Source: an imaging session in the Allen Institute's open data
# Fidgets rouse the inhibitory cells of visual cortex, and each new picture damps many of them for seconds

The mouse in this session never really ran. It sat head-fixed on a wheel in front of a striped pattern, shifted its feet now and then, and drank some of the water it was offered. Yet a shuffle of about a centimetre excited up to 95% of the inhibitory neurons recorded in its primary visual cortex, twice as strongly as a rotation of the entire picture did.

Vision acted on these cells in less obvious ways. Each new picture set off a brief volley and then, in a third of the cells, a trough lasting seconds. And long after the volley had passed, the cells still signalled which picture was on the screen. They even told apart two sets of stripes with the same orientation. All the measurements below come from one 15-minute session in one mouse.

## The circuit and the session

Cortical inhibitory neurons fall into a few families, known from other work. Parvalbumin (PV) cells supply fast inhibition near the cell bodies of excitatory neurons. Somatostatin (SST) cells inhibit dendrites. VIP cells mainly inhibit SST cells, and so can release excitatory neurons from inhibition. Lamp5 cells dominate layer 1, and Sncg cells form a small fifth group. More activity in this mixture need not mean more inhibition of excitatory cells.

This six-month-old male made the calcium indicator jGCaMP8s in inhibitory neurons of all families, which cannot be told apart here. Eight planes, 400 µm wide and 40 to 320 µm deep, were imaged about 11 times a second, from layer 1 through layer 2/3. They held 713 cell bodies, not counting 15 possible duplicates. Activity is given as ΔF/F, the percentage change in a cell's fluorescence.

The session is the opening stage of training on a change-detection task, whose published protocol uses a stationary full-screen grating (Garrett et al., 2020, eLife). The grating turned by 90° every 5.5 to 11 seconds, 120 times in all, among four angles: 0°, 90°, 180° and 270°. A 5 µl drop of water followed each change by about 0.12 s, whatever the mouse did. The screen had no grating for 20 s at each end.

The mouse licked within 2.5 s of 65 changes, or 54%, against 36% by chance. Its interest faded: it licked after 29 of the first 40 changes and 14 of the last 40, and its typical delay grew from 0.5 to 1.1 s.

## 1. A fidget recruits nearly every cell

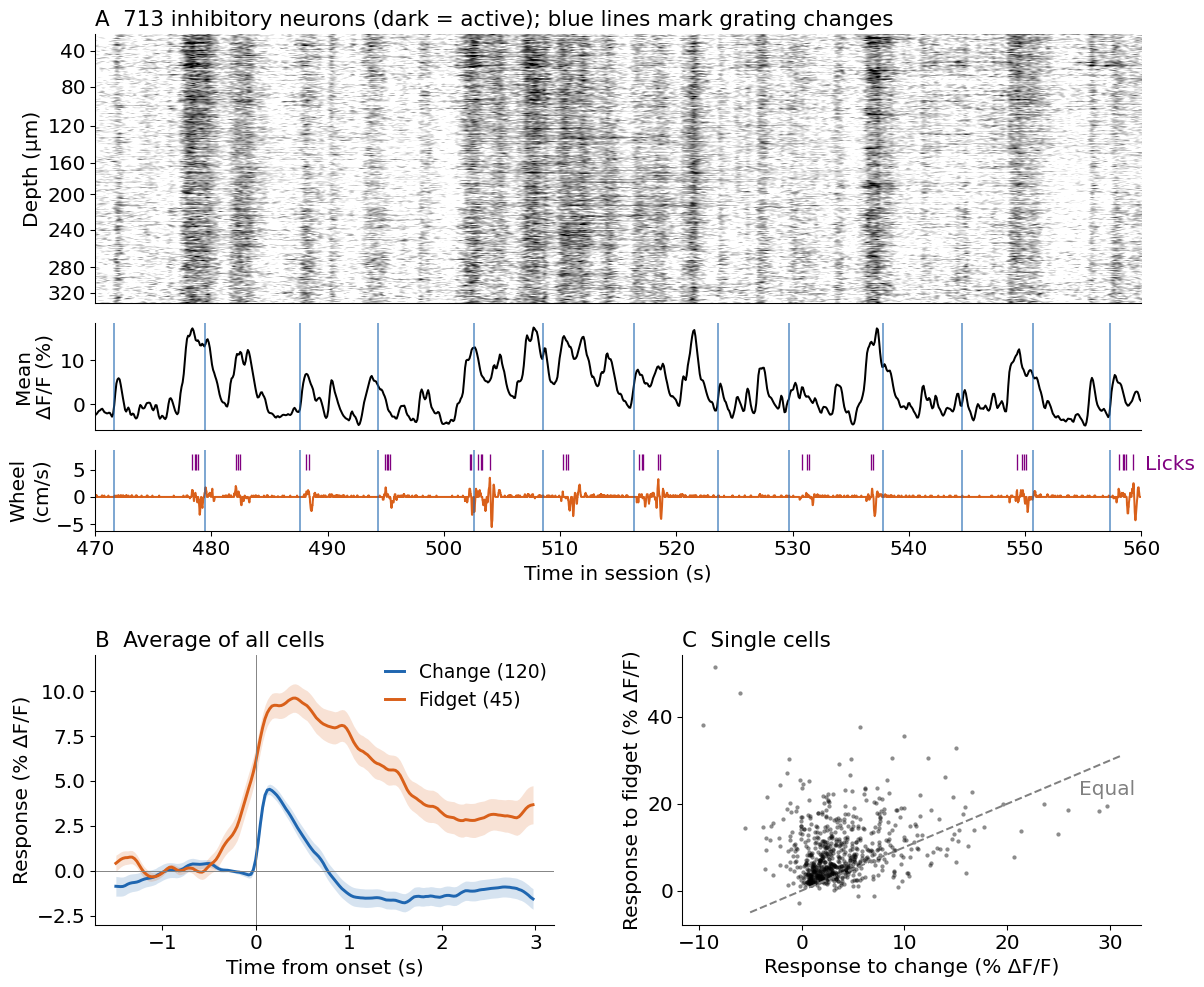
The dark vertical bands in panel A are surges that span all depths, and most fall between changes. Forty-five times, well clear of a change, the mouse broke a period of stillness by rocking the wheel, typically through 1.2 cm. These fidgets excited 677 of the 713 cells and suppressed almost none. Mean activity peaked at 9.6% ΔF/F, against 4.5% after a grating change, or 5.4% after a change that found the mouse still. In 85% of cells the fidget was the stronger event (panels B and C; shading shows standard errors). Wheel movement and licking predicted 38% of the variance of mean activity in held-out stretches of the session. The timing of the changes predicted 1%.

The surge began about a quarter of a second before the wheel moved, and took until 1.6 s to fall by half. It was just as large in the 19 fidgets without licks. Shaking of the tissue is an unlikely cause, since that should dim some cells as it brightens others. Glow from the surrounding axons and dendrites, the neuropil, may contribute, but 451 cells (63%) remained excited with that glow subtracted in full.

The wheel does not explain every surge. Of 178 abrupt surges between changes, about 12 a minute, only 64% came near a movement or lick, against 56% by chance. Across cells the remainder still resembled the fidget response (correlation 0.84) much more than the visual one (0.33).

The probable cause is a brief rise in arousal. Axons that release acetylcholine and noradrenaline in cortex become active even with small facial twitches (Collins et al., 2023, eLife), and such twitches would go unseen here. Eye movements across the stripes could add visual drive, although the few fidgets in front of the blank screen also raised activity.

## 2. A change sets off a fast, widely shared volley

A grating change excited 476 cells (67%) and immediately suppressed only 8. With the neuropil subtracted in full, 238 remained excited. The volley reached half height in about 50 ms, peaked by 0.15 s and was over by 0.8 s. It began before the water came, so its onset is visual.

Of the excited cells, 88% rose on average for all four gratings. This is the expected behaviour of interneurons that pool input from many differently tuned excitatory cells. The volley was similar whether or not the mouse went on to lick (4.1% and 3.4% ΔF/F over its first half second), and it showed no reliable trend across the session. The cells therefore kept registering changes after the mouse had largely stopped answering them.

## 3. A trough follows, even while the mouse drinks

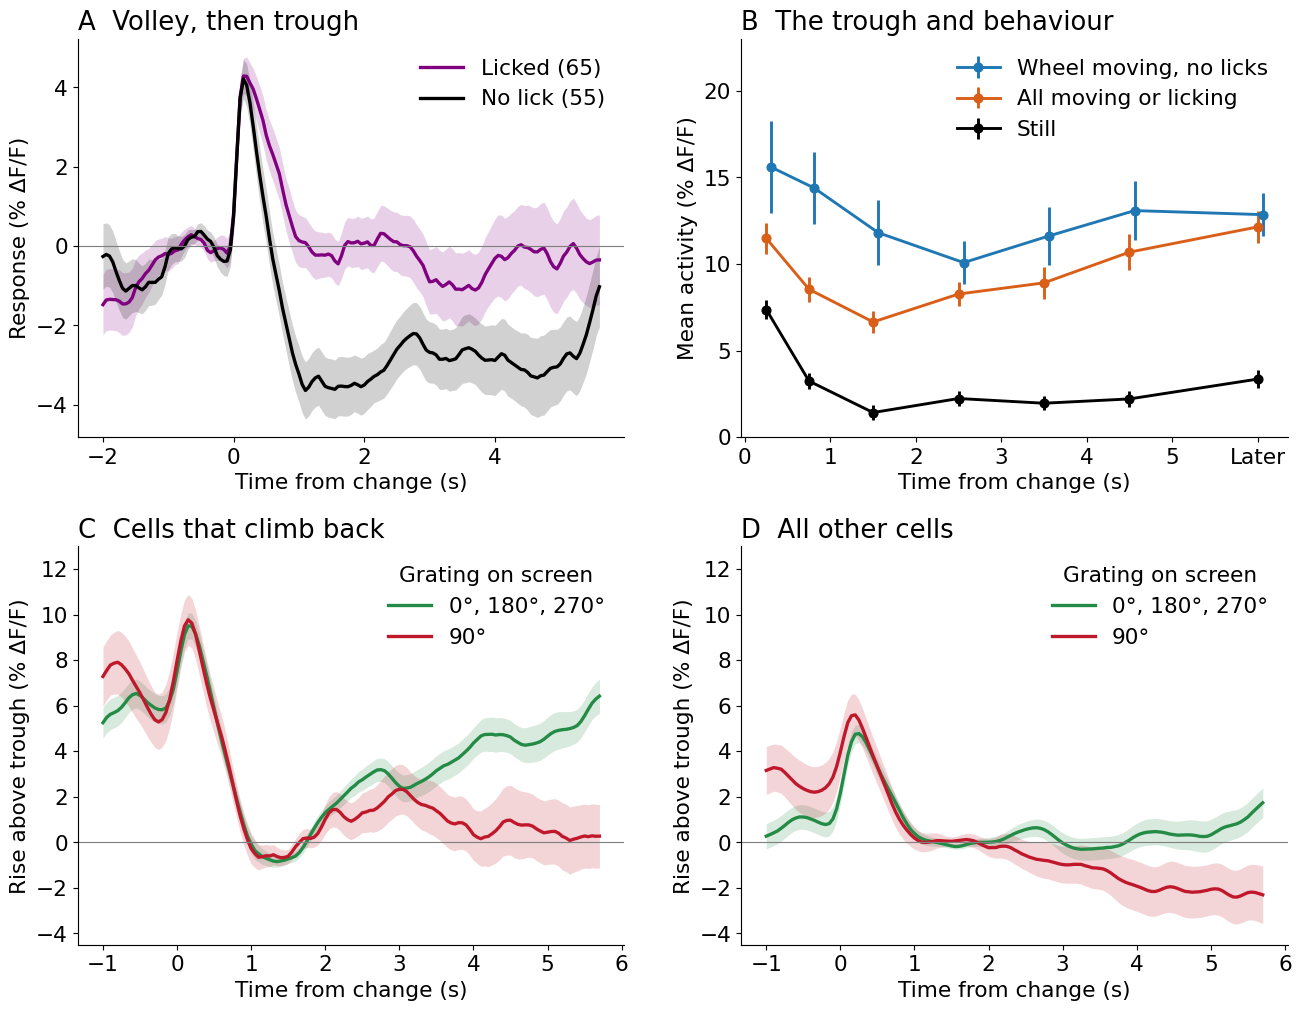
Between 1 and 2.5 s after a change, 249 cells (35%) were below their earlier level and only 26 were above it. About half of the suppressed cells had just taken part in the volley. Across the population, firing inferred from the calcium signal dropped by 44% around the one-second mark.

The trough does not require drinking. It was plainest when the mouse ignored the water, at −3.2% ΔF/F (panel A). It also followed the 25 changes around which the mouse was entirely still (−2.4%, against +0.3% in equally still periods without a change), and the 21 that arrived in the middle of a movement (−2.8%). When the mouse licked, the lift from moving and the trough roughly cancelled.

While the mouse moved or licked, mean activity was 6.5% ΔF/F at 1 to 2 s after a change, and 11.7% once five seconds had passed (panel B). In a still mouse the values were 1.4% and 3.4%. The wider gap during movement need not mean that a change scales activity down, because four-fifths of the early movement accompanied licking for the fresh drop. In the scarcer movements without licks, the gap was small and uncertain (11.8% against 12.8%).

Drinking thus came with surprisingly little inhibitory activity. Activity averaged 6.4% in the 44 bouts of licking that promptly followed a drop, against 10.0% in the 40 bouts that began later in the interval, although the prompt bouts held more licks. Only 15 cells were more active in prompt bouts, and 225 were less active. The trough may explain this, or self-started bouts may bring more arousal. In other work, reward activates most VIP cells across cortex early in learning (Szadai et al., 2022, eLife). No widespread extra response to fresh water stood out in this mixed population, although the late licks may also have found leftover water.

My guess is that a fresh grating engages a minority of inhibitory cells that hold down the others, or that it briefly lowers the excitation they all share. Since water followed every change, an effect of the drop or the sound of its valve cannot be excluded.

## 4. Some cells climb back, and one picture makes the population sag

In 52 cells, activity was clearly higher at five seconds than in the trough, while some 30 to 40 others declined. A ramp towards the next reward invites the idea that the cells expect it. In trained mice, VIP cells do ramp up before familiar, predictable images (Garrett et al., 2020).

Climbing cells, picked on some trials and measured on others, rose by about 5% ΔF/F under the 0°, 180° and 270° gratings (panel C). Under the 90° grating, which promised the same water, they ended about where they had started. But the rest of the population also sank under that grating, by 2.2%, while holding roughly level under the others (panel D). Movement did not explain the difference between gratings. Measured against the other cells, the climbers rose under all four, by 2.6% at 90° and about 4% otherwise.

The picture therefore shapes the recovery, but that alone does not rule out expectation. The better evidence against it is that the climb was already full-sized in the first third of the session, and that the mouse did not lick faster as the next change approached.

My guess is slow sensory adaptation. While a small, high-contrast grating drifts, PV and VIP cells are known to grow more active over seconds as most SST cells fade (Heintz et al., 2022, Nature Communications). A fading source of inhibition, which one grating keeps engaged better than the others, could produce both the trough and this uneven recovery.

## 5. The cells tell a grating from its own half-turn

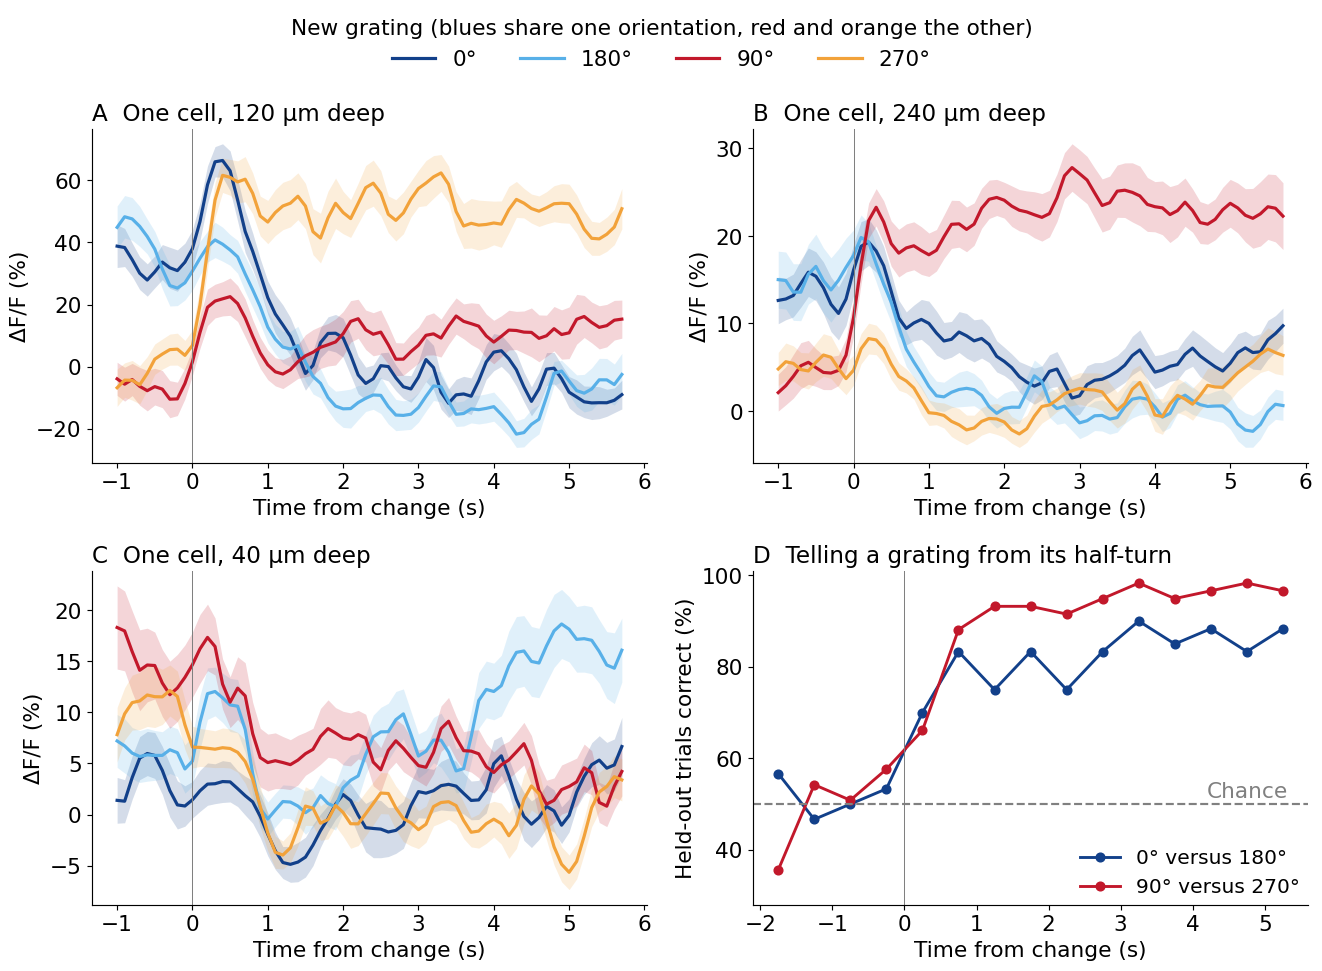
A motionless picture might be expected to fade from cortex within a second or two. Instead, 193 cells (27%) had different activity under the four gratings at 3.5 to 5.5 s after the change, typically by 8% ΔF/F between best and worst. From this late activity the grating could be identified on 114 of 119 held-out trials. Accuracy was the same whether or not the mouse had licked, and it survived the removal of movement-related activity and of neuropil. Such cells were commonest in layer 1, making up 41% of cells at 40 µm and 18% to 30% in the other planes.

Orientation is only part of what they signalled. The 90° and 270° gratings have parallel bars, yet 102 cells distinguished them, and 27 distinguished 0° from 180°. The population separated these pairs on 98% and 92% of trials. A half-turn altered the pattern of activity about as much as a quarter-turn did.

Panels A to C show three of the clearest cells. The first two hold a plateau for one grating and largely ignore its parallel twin. The third takes almost four seconds to show its preference. Such cells were the exception, and the commonest pattern was the shared sag: 118 of the 193 were least active under the 90° grating. The distinction between twins appeared within the first second and showed no sign of fading (panel D).

A half-turn of a stationary grating can only alter where the light and dark bars fall. The cells therefore probably report the light, dark or edge lying over their part of the visual field. In support, the neuropil's preference between 0° and 180° shifted smoothly across the imaged patch (correlation with position 0.63), as a map of visual space would predict. The cell bodies showed this only faintly (0.16), and the other pair showed no such simple gradient.

Interneurons are known to be weakly tuned for orientation (Bugeon et al., 2022, Nature). But a cell that pools neighbours of every orientation still pools them from one place. With wide stationary bars, that could be enough to make it selective.

## 6. Deep cells tend to be fast, and the slowest lie in upper layer 2/3

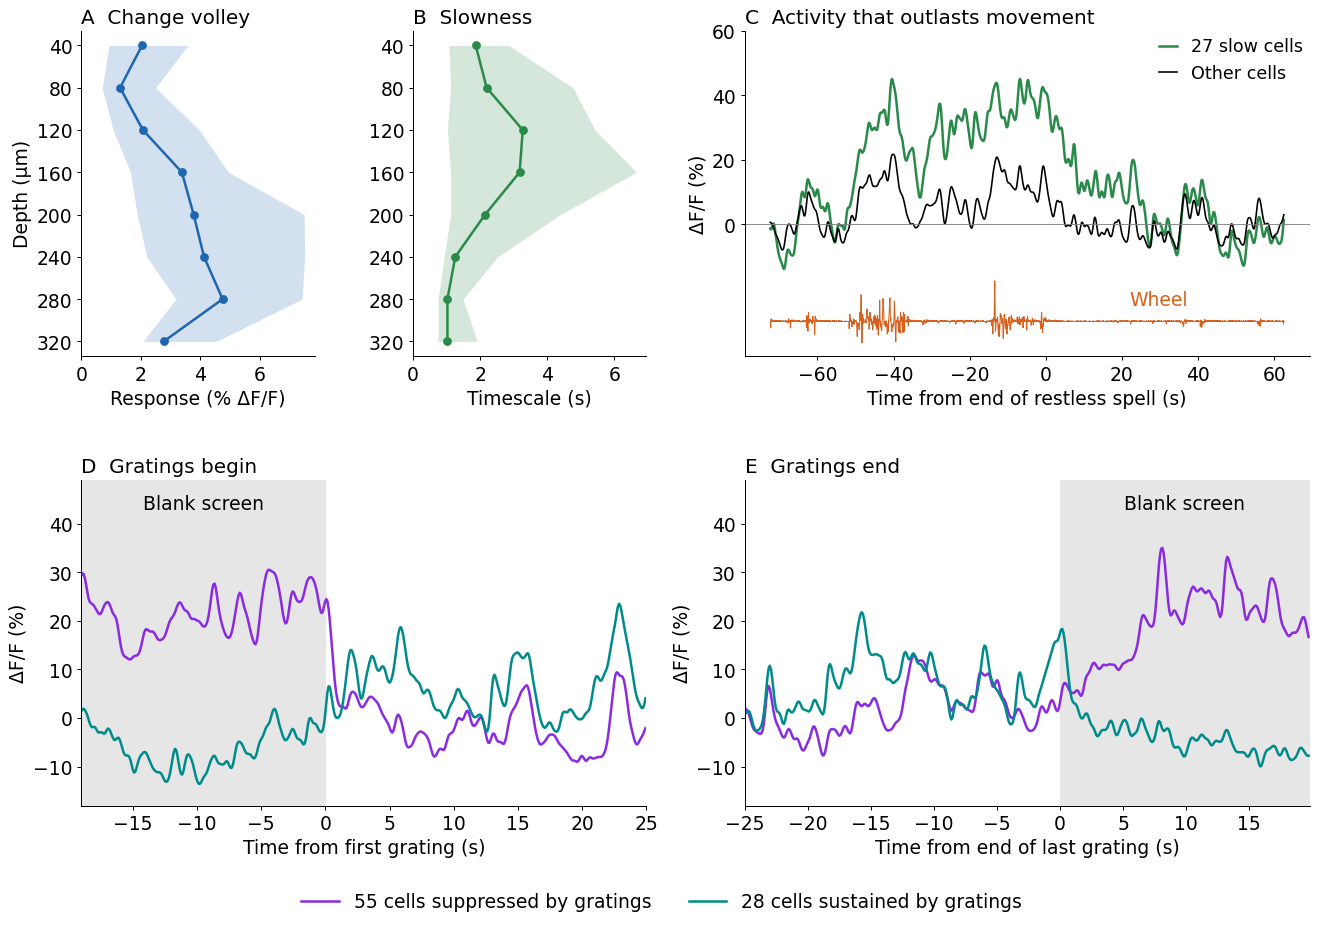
The volley grew with depth (panel A; points are medians and shading covers the middle half of cells). It excited 57% of cells at 40 to 120 µm and 81% at 240 to 280 µm, where it was about twice as large. Some of this may be neuropil, since full subtraction cut the ratio to 1.4, and the volley weakened again in the deepest plane.

Cells also differed in how long their activity stayed correlated with itself (panel B). This was typically 3.3 s at 120 to 160 µm and 1.0 s at 280 to 320 µm. Brightness exaggerates the contrast: faint cells, commoner at depth, shared the neuropil's fast tempo in both places. Among the brightest third, the upper cells were still twice as slow. Each cell kept its tempo between the two halves of the session (rank correlation 0.84). Of the fastest third of cells, 85% joined the volley, against 50% of the slowest third.

The mouse had two long restless spells during the gratings. Twenty-seven cells stayed active after the first, and 19 of them lay at 160 or 200 µm. They did the same after the second (panel C). From 5 to 20 s after the wheel stopped, they remained 14% ΔF/F above their usual level, while the other cells were back at theirs.

A plausible guess is that the fast, deep cells include PV cells, close to the visual input from layer 4, and that the slow ones include VIP cells following a lingering arousal signal. Cell types also clear calcium at different rates, so slow fluorescence need not mean equally slow firing.

## 7. Some cells are held down by any grating

The blank screen revealed a suppression that no comparison between gratings could show (panels D and E). Fifty-five cells (8%) were more active in both blank periods than in 95% of equally long stretches with gratings. Two randomly chosen stretches typically shared no such cells. When the first grating appeared, this group fell from about 25% to 3% ΔF/F in just over a second, although the mouse stopped moving at the same moment. When the last one vanished, the group rose over several seconds, peaking with a fidget at eight. Another 28 cells did the opposite and sank when the screen was blank.

There were only two blank periods, but movement alone is a poor explanation. Cells picked only from the first, when the mouse was restless, were 10% ΔF/F above their usual level in the nearly motionless second, against 2% for other cells. The suppressed cells were commonest at 200 to 240 µm and rare in layer 1. Half of them were briefly excited by changes, so the same cell can be driven by a transition and held down by the picture that remains.

VIP cells are known to be suppressed by high-contrast gratings (Millman et al., 2020, eLife), and Sncg cells that respond to gratings are almost always suppressed (Bugeon et al., 2022). Both are candidates. The trough after a change seems largely a separate matter, since it appeared in 39% of these cells and 34% of the rest.

## 8. Activity is dense, and few recorded cells are unresponsive

Seventy-eight cells (11%) showed no detectable response to changes, to particular gratings or to the blank screen. Fidgets excited 68 of them, and more than half even with the neuropil subtracted in full. Some probably had visual responses too small to detect. A cell that never lit up, however, could have been missed altogether.

The population moved largely as one. Activity was positively correlated in 98% of cell pairs, with a median of 0.22, or in 82% with a median of 0.11 after full neuropil subtraction. Only five cells ran against the population mean. The strongest tenth of the cells supplied just a third of the volley.

Single responses were nonetheless small. On an average change, 11% of cells rose beyond their ordinary range of fluctuation, against 5% by chance. Calcium events large enough to clear the noise were rare: the typical cell had 0.9 a minute, each about 44% ΔF/F high and 1.2 s wide. Two-thirds of them came during movement or licking, which filled 39% of the time. This fits cells that fire continuously and signal by modest shared shifts in rate.

## What this suggests

At the start of training, these inhibitory cells carried three signals at once. The largest followed the animal's own stirring. A brief one marked each change. A lasting one depended on the picture and on how long it had been there. None gave clear evidence of a learned expectation.

Each drop of water arrives at the peak of the volley, so the mouse drinks as the trough sets in, while many inhibitory cells are unusually quiet for a moving animal. It is tempting to think that this opens a window for plasticity. That remains a guess until the quiet cells are identified and their excitatory targets are recorded.

